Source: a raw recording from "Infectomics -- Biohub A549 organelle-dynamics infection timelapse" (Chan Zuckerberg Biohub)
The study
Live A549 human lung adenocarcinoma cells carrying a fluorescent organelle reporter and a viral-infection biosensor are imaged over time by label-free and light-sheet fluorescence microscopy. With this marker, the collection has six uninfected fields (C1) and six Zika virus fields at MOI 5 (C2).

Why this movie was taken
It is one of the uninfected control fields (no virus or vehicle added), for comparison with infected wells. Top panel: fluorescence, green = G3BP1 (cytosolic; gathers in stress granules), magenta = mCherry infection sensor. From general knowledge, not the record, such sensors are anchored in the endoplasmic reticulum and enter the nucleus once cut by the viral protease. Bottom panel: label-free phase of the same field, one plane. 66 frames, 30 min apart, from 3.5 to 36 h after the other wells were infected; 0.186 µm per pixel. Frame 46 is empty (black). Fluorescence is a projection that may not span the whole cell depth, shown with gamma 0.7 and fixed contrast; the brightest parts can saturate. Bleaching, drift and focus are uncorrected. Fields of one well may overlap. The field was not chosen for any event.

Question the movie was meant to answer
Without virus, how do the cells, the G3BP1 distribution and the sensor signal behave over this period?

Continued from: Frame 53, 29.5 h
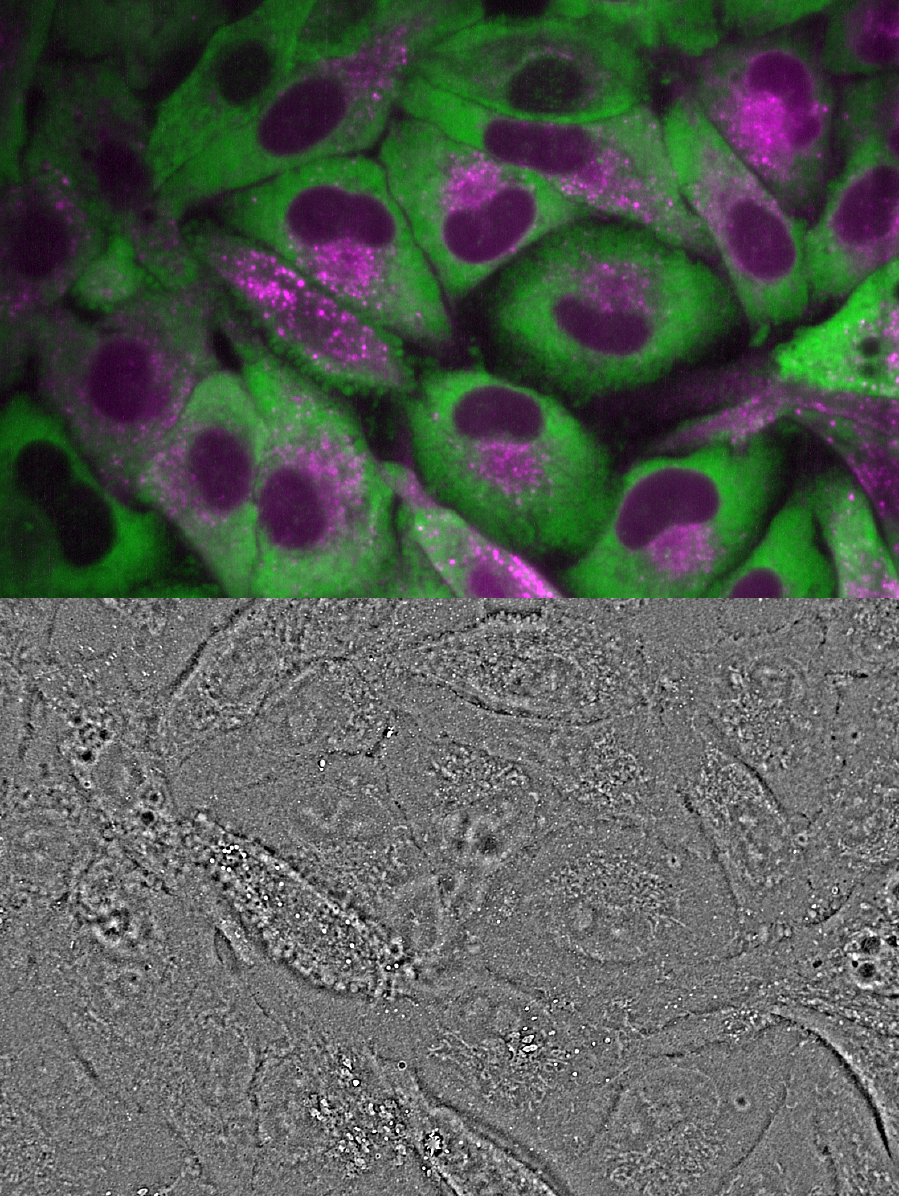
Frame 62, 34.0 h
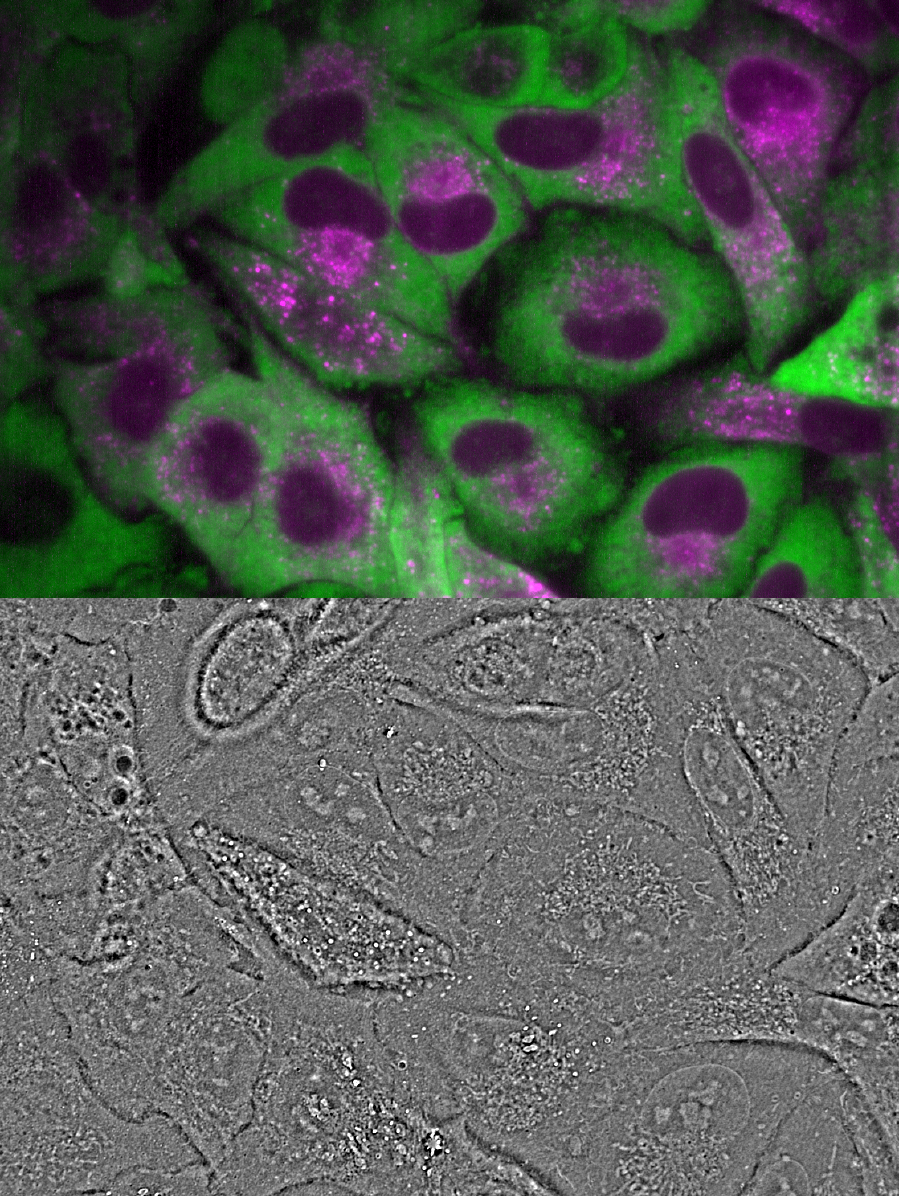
Proliferation continues late in culture: the sensor-poor cell at the top of the upper island divides and its neighbour rounds up. The first is spread at 31.5 h, round with G3BP1 across its former nuclear space at 32.5 h, pinched into two bodies at 33.0 h and two smooth-edged cells by 33.5 h. By 34.0 h both daughters have small G3BP1-excluding nuclei. The neighbour's nucleus is clear until 33.5 h but filled with G3BP1 at 34.0 h, so it has probably entered mitosis.

On the right, the sensor-rich cell advances beneath the vacuolated cell. Its thin process broadens first, then its nucleus follows by 33.5 h with puncta ahead, as expected if the centrosome leads migration. Above it, the narrow cell reverses polarity around 32.5 h: its nucleus moves to one end while puncta fill the opposite tail, probably by microtubule-based repositioning.

The triangular cell flattens and loses most blebs by 34.0 h, further evidence of reversible contractility. The two-lobed nucleus at lower left also rounds without division. The compact body near the left margin persists, still filled with G3BP1, many hours after it shrank, so it has not lysed. G3BP1 forms no stress-granule pattern, and nuclear mCherry shows no convincing sustained rise.

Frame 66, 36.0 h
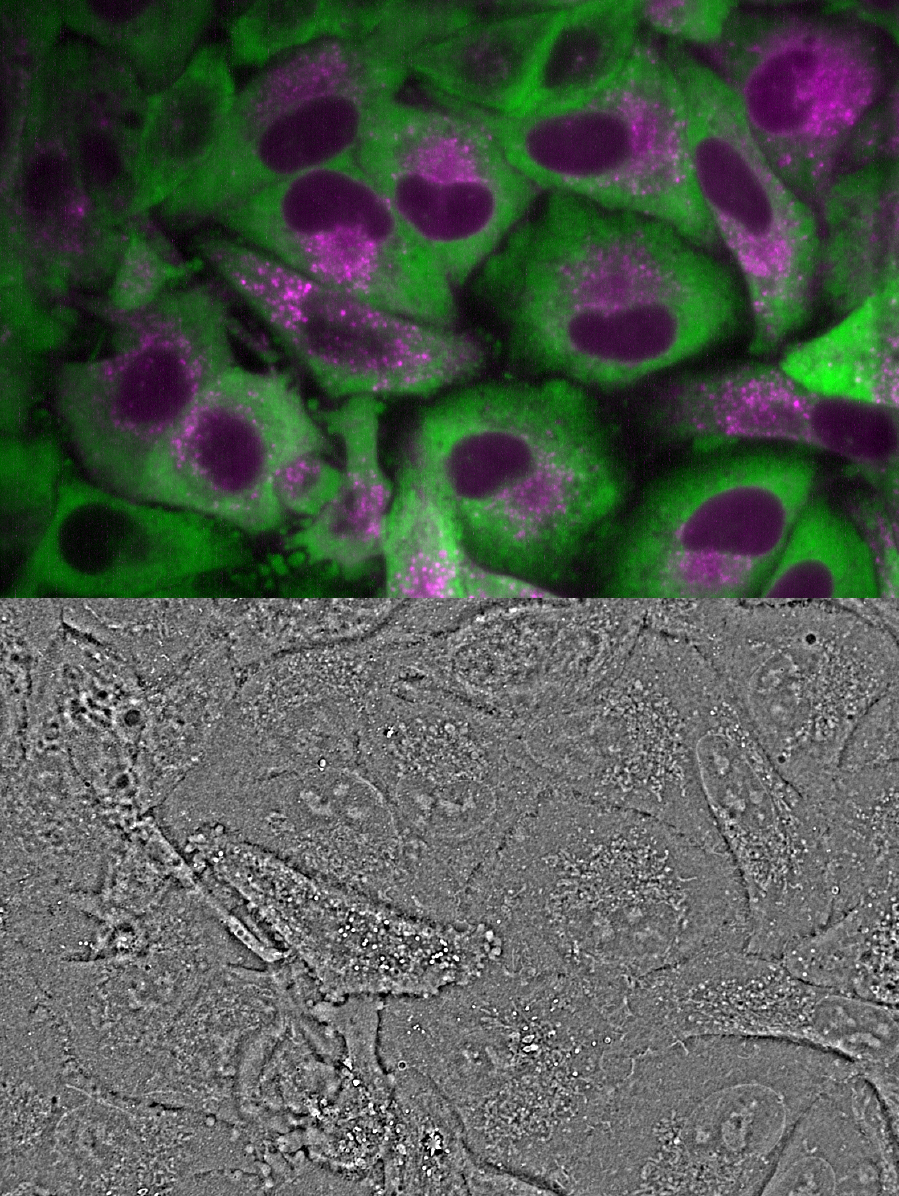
Division continues to the end of the recording. The cell at the inner end of the lower-left trio keeps a round nucleus ringed by sensor puncta until 35.0 h. By 35.5 h it has contracted, with G3BP1 in the former nuclear space and puncta on both sides. At 36.0 h two bodies take its place, one small and round, the other with a long process, probably daughters respreading unequally. Puncta cover much of both, so envelope re-formation is unclear.

The sensor-poor cell at the lower-left edge rounds up at 34.5 h, then reflattens with a nucleus that enlarges through 36.0 h. It probably divided with its sister out of view, so its earlier nuclear rounding may have preceded mitosis. The upper-island cell that was round at 34.0 h has probably divided by 34.5 h: two bodies lie on opposite sides of where it stood, one ragged and respreading, and both show G3BP1-poor nuclei that become clearer by 35.5 h.

Blebs return at the triangular cell's tip. The compact body near the left margin is still intact and G3BP1-positive. With no stress-granule pattern or clear nuclear mCherry rise, growth and crowding up to 36 h leave both readouts near baseline.

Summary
Uninfected A549 cells kept growing, moving and dividing for 32.5 h while both reporters stayed near baseline. About fourteen divisions, some inferred from one visible daughter, run from 5.5–6.0 h to 35.5–36.0 h. Each cell rounds, often on retraction fibres, and G3BP1 enters the former nuclear space as the envelope breaks down, often leaving a dark band that is probably chromosomes (10.0 h, 24.5 h). Two daughters usually appear within 30–60 minutes; their nuclei exclude G3BP1 again, then swell and often curve around sensor puncta over the next hours. Division and spreading fill about half of the open space by 17.5 h and most of it by about 21 h, so later cells grow in a crowded sheet.

Sensor puncta, probably lysosomal or aggregated, cluster beside interphase nuclei and reach both daughters in the divisions where they could be followed. mCherry is known to keep fluorescing in lysosomes (PMC3931630). The triangular cell blebs on and off throughout. One cell near the left margin shrinks from about 22 h into a compact, G3BP1-filled body that is still intact at 36 h; injury is likely, death not shown.

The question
The movie answers this partly. Without virus, cells remain mostly adherent and proliferative, and G3BP1 stays largely diffuse and excluded from interphase nuclei, without dispersed stress granules, through crowding and mitosis (3.5, 10.0, 17.5, 24.5 and 36.0 h). Two local exceptions are a single juxtanuclear focus in one cell and later its daughter, and a transient mottled patch in another. The sensor stays mainly in perinuclear puncta, with faint nuclear signal from the start and no convincing sustained rise. Puncta lying over re-forming nuclei (11.5 h, 28.5 h) could be mistaken for cleavage, and so could a step in the sensor channel's background at 18.5 h.

In one infected field of the same plate, by contrast, many nuclei outshine the surrounding cytoplasm in the sensor channel by 18 h, by about twofold in the brightest, and dispersed G3BP1 spots appear around 23–27 h. The quiet control therefore does not reflect reporters that cannot respond. Small or brief granules could still be missed at 30-minute intervals in a partial-depth projection, and slow intensity trends cannot be separated from bleaching, focus or cell height.

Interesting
First, nuclei repeatedly indent where puncta gather (3.5, 18.5, 26.5, 36.0 h), and the cluster and dent can turn together. A centrosomal organelle mass may shape the nucleus. The association is strong, the cause uncertain. Label centrosomes, lysosomes and lamin A/C, then depolymerise microtubules or disperse lysosomes and measure the dent.

Second, one G3BP1 focus about 1 µm across sits inside the sensor cluster of the large, flat lower cell from about 16 h until 24.0 h, just before it divides, and a similar one is seen in a daughter from 27.0 h. It may mark the centrosome or an aggregate held there; its presence is clear, its identity a guess. Co-label pericentrin and a second stress-granule protein. An automatic granule counter should not score it as stress.

Third, the triangular cell blebs and recovers repeatedly, and was not seen to divide while neighbours did. It may be a stressed, arrested or senescent cell with unstable contractility. Reversibility is clear, the cell state a guess. Image myosin II and a cell-cycle reporter, test senescence markers, inhibit ROCK, and lower the light dose.

Fourth, a mottled G3BP1 patch beside an upper-island nucleus appears at 23.0 h, reaches about 11 µm by 23.5 h and is gone by 28.0 h. Phase shows no engulfed body and the cell's edge is blebbing, so a protrusion from its upper surface is a good candidate; a condensate or engulfed fragment is possible. A membrane marker and 3D imaging would decide.

